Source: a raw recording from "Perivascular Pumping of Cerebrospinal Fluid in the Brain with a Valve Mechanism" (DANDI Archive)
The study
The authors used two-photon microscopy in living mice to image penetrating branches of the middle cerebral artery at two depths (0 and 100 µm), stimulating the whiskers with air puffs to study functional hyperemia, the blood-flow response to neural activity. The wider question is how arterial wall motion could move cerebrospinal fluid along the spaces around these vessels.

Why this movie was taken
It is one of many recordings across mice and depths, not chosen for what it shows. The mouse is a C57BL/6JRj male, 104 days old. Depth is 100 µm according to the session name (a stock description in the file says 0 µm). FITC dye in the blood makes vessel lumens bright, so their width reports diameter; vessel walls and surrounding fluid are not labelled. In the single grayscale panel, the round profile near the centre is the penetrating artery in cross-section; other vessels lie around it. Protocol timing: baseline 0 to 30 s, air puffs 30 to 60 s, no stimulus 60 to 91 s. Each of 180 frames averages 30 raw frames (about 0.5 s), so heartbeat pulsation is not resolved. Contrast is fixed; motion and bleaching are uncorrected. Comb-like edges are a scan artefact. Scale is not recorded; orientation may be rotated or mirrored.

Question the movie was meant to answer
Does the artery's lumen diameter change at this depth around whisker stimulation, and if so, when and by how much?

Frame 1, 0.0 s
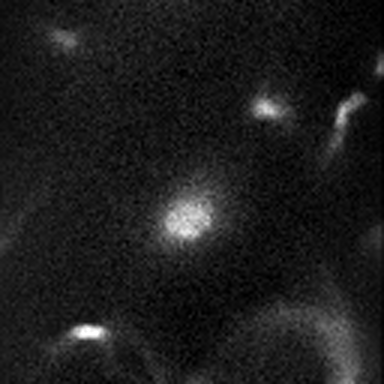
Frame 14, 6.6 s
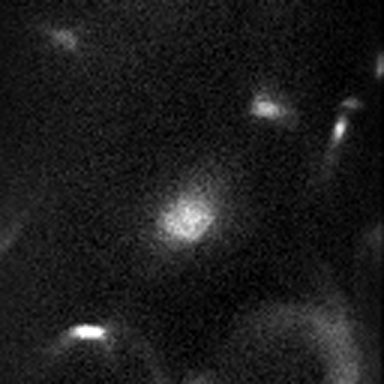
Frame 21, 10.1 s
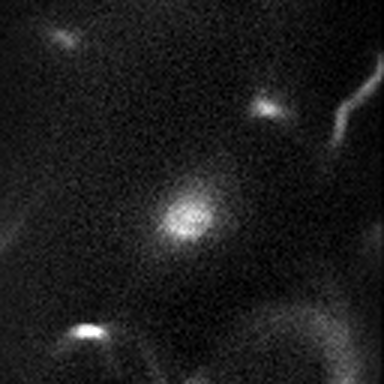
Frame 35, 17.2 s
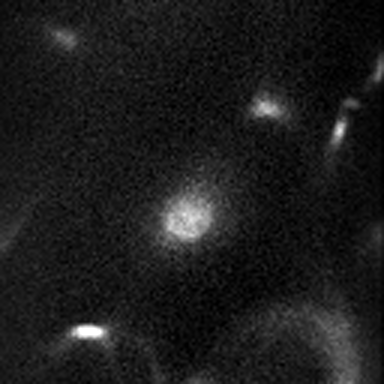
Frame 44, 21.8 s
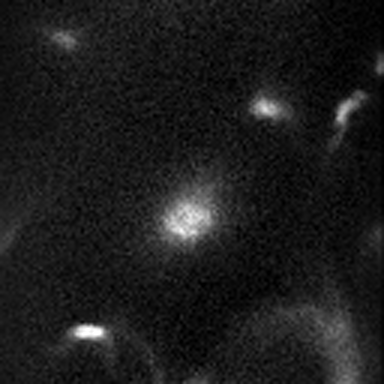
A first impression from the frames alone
The stalled capillary keeps returning to a few nearly identical cell-plasma arrangements. Seen: separate stalls repeat the same patterns. (a) A bright pocket below the bend with a small dim hook of plasma just past it at 6.6, 17.2-17.7 and 49.2 s. (b) A dark bend with an isolated pocket beyond it and a lower-limb pocket at 12.7, 31.9 and 40.0 s, with the lower limb dim at the first two and bright at 40.0 s. (c) A gap just past the bend with plasma at the neighbouring segment at 15.2, 33.4, 46.6, 51.7 and 80.1 s. (d) Plasma filling the bend with the gap next to the neighbouring segment at 0-2.5, 21.8-30.9 and 56.8-72.5 s. Continuous columns occur between many of these. In (b) to (d) the main dark stretch looks similar in length by eye. Knowledge: FITC in plasma is excluded from blood cells, so dark stretches are probably cells. Inference: random jams of a passing cell train should vary more. Recurrence suggests either fixed docking sites (a wall irregularity, an endothelial nucleus or a pericyte constriction) or one resident cell shuttling among them. The repeated hook with a dark notch could be plasma curving round one cell shape. The notes treat each stall separately and do not consider a small set of preferred states.

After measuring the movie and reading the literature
Blood cells repeatedly halt at one capillary spot
In a 90-second movie of one tiny brain vessel in a living mouse, four of six pauses lasting about 1.5 seconds or more had the dark gap left by blood cells ending at nearly the same place, while most of the other "repeating patterns" were cells caught in slow transit.

Plasma dye leaves blood cells dark, so a halted cell or short stack shows as a gap in a bright capillary. The first reader saw the gaps in one kinked capillary return to four arrangements and proposed fixed docking sites or one resident cell shuttling.

The strongest evidence against a fixed site comes first. Registered on the capillary itself, the gap that sits in recording 2 for 90 s has its edge at 27-29 px, about 10 px from the site in this movie; the gaps overlap but do not coincide. Chance is weakly excluded: p runs from 0.001 to 0.21 with the definition of an arrest. And the gaps are not alike: 25-27 px in three arrests, 17-19 px in the long late one.

What remains is one part of the observation. In this movie, 4 of 6 arrests lasting three frames or more have the gap's edge at 16-17 px, beside the neighbouring segment, drifting to 17-20 with jogs; the other two lie at 45-48. The rest of the reader's patterns are mostly transit. Past the bend the gap slides from 47 to 42 in frames 93-97, and from 46 to 18 in 103-107. The hook and the isolated pocket are plasma between a leading gap and a second one about 40 px behind, and they do not form clean classes. Half-second averaging could have made some of the blurred hooks; it could not make a sharp gap that holds for seconds.

A single shuttling cell is unlikely but not excluded: 39 of 52 confident steps go one way, two gaps can be present together, and two lengths stop at the same edge. Thirteen backward steps show that the net drive is weak.

The cause is untested. The neighbouring segment stays bright (0.8) when flow dims the capillary to 0.6, which suggests a junction or wider vessel, but no branch is resolved. The lumen at the site is no narrower than the lower limb, which goes against a strong fixed constriction, not against adhesion or a nucleus. Walls are unlabelled, and cell type and scale cannot be read.

Repeated stalling of particular capillaries is established. The nearest paper opened shows block sites clustering near pericyte somata in Alzheimer-model mice. Left as new is only a shared edge for successive arrests in one capillary of one wild-type mouse, in one movie. The source record concerns arteries; its paper could not be found. Raw 59-Hz frames, with pericytes and white cells labelled, would decide it.

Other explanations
1. Wall feature (pericyte tone, endothelial nucleus, adhesion), ~30% as the cause. For: two gap lengths, same edge; part-filled strand in recording 2 is 7.5-9 px wide there against 10-11 px in recording 6. Against: recording 2 is narrower at the bend too (8.5-10.5 vs 12-15), so focus or overall calibre may explain it; in recording 6 the site (10-11 px) is not narrower than the lower limb (9.5 px), though narrower than the bend (13-15); edge differs in recording 2. Test needed, labelled walls: cannot be run.
2. Random stopping, ~20%. For: p up to 0.21 under the strictest arrest definition; 2 of 6 arrests elsewhere; recording 2 mismatch. Against: p 0.001-0.09 under seven of nine definitions.
3. Several discrete preferred states, as proposed, ~8%. For: (c) recurs in separate passages. Against: continuous sliding; (a) and (b) do not cluster.
4. One resident cell shuttling, ~7%. For: 13 backward steps; a 25-px gap in three arrests and in recording 2. Against: 39 forward steps, two gaps at once, a 17-px gap later, blurred flow between stalls. Not strictly excluded, since 0.5-s averaging hides fast passage.
5. Motion or focus artefact, ~2%: other vessels steady, drift below 1 px.

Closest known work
Nearest: PMC11537984 (opened in passages): 119 capillary block sites in Alzheimer-model mice lie closer to pericyte somata than random. Same: non-random stopping sites in cortical capillaries, FITC plasma dye, two-photon. Differs: disease mice, a population of sites with labelled pericytes. Left as new: only that repeated short arrests in one wild-type capillary share an edge in one movie.
PMC10495839 (opened in passages): a subset of capillaries stalls repeatedly, most stalls are very short, shown on line-time images. Differs: in the passages read, counts stalls per capillary, not the position within it.
PMC12340613 (opened in passages): states that stalls recur in the same capillaries and can last minutes; no stopping position in passages read.
PMC8962364 (opened in passages): "re-stalled" segments two weeks apart; segment level only.
PMC10503221 (opened in passages): endothelial nuclei and microvilli may raise local resistance; no arrest data.
PMC13351919 (abstract opening only, not opened): red cells linger in arteriole bifurcations; a different vessel.

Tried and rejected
Pattern clustering: only (c) and (d) hold together. Edge histogram of moving gaps, also peaked at 16-28: those frames include cells half-arrested, so not used as evidence. Local narrowing: none specific to the site. Stimulus link: jogs at 28.9-30 s and 58.8-59.8 s fall near puff on and off, but n is 2 and artery diameter is unchanged in them. Recording 2 as an exact replicate: rejected after capillary-local registration. Bright pocket below the bend: this vessel is brightest there in every plasma-filled frame, so not a stall feature. Last 10 s: bright column (Z ~0.9 vs ~0.6 in flow) fits plasma nearly free of cells, not resumed cell flow. Averaging: each frame is a mean of 30 raw frames, so blurred hooks and half-dark gaps may be made by averaging, and cells passing within 0.5 s are lost; a sharp gap constant over 3 or more frames cannot be. Bicubic 3x enlargement makes 1 px a third of a raw pixel, so agreement "within 1 px" is at the resolution limit.

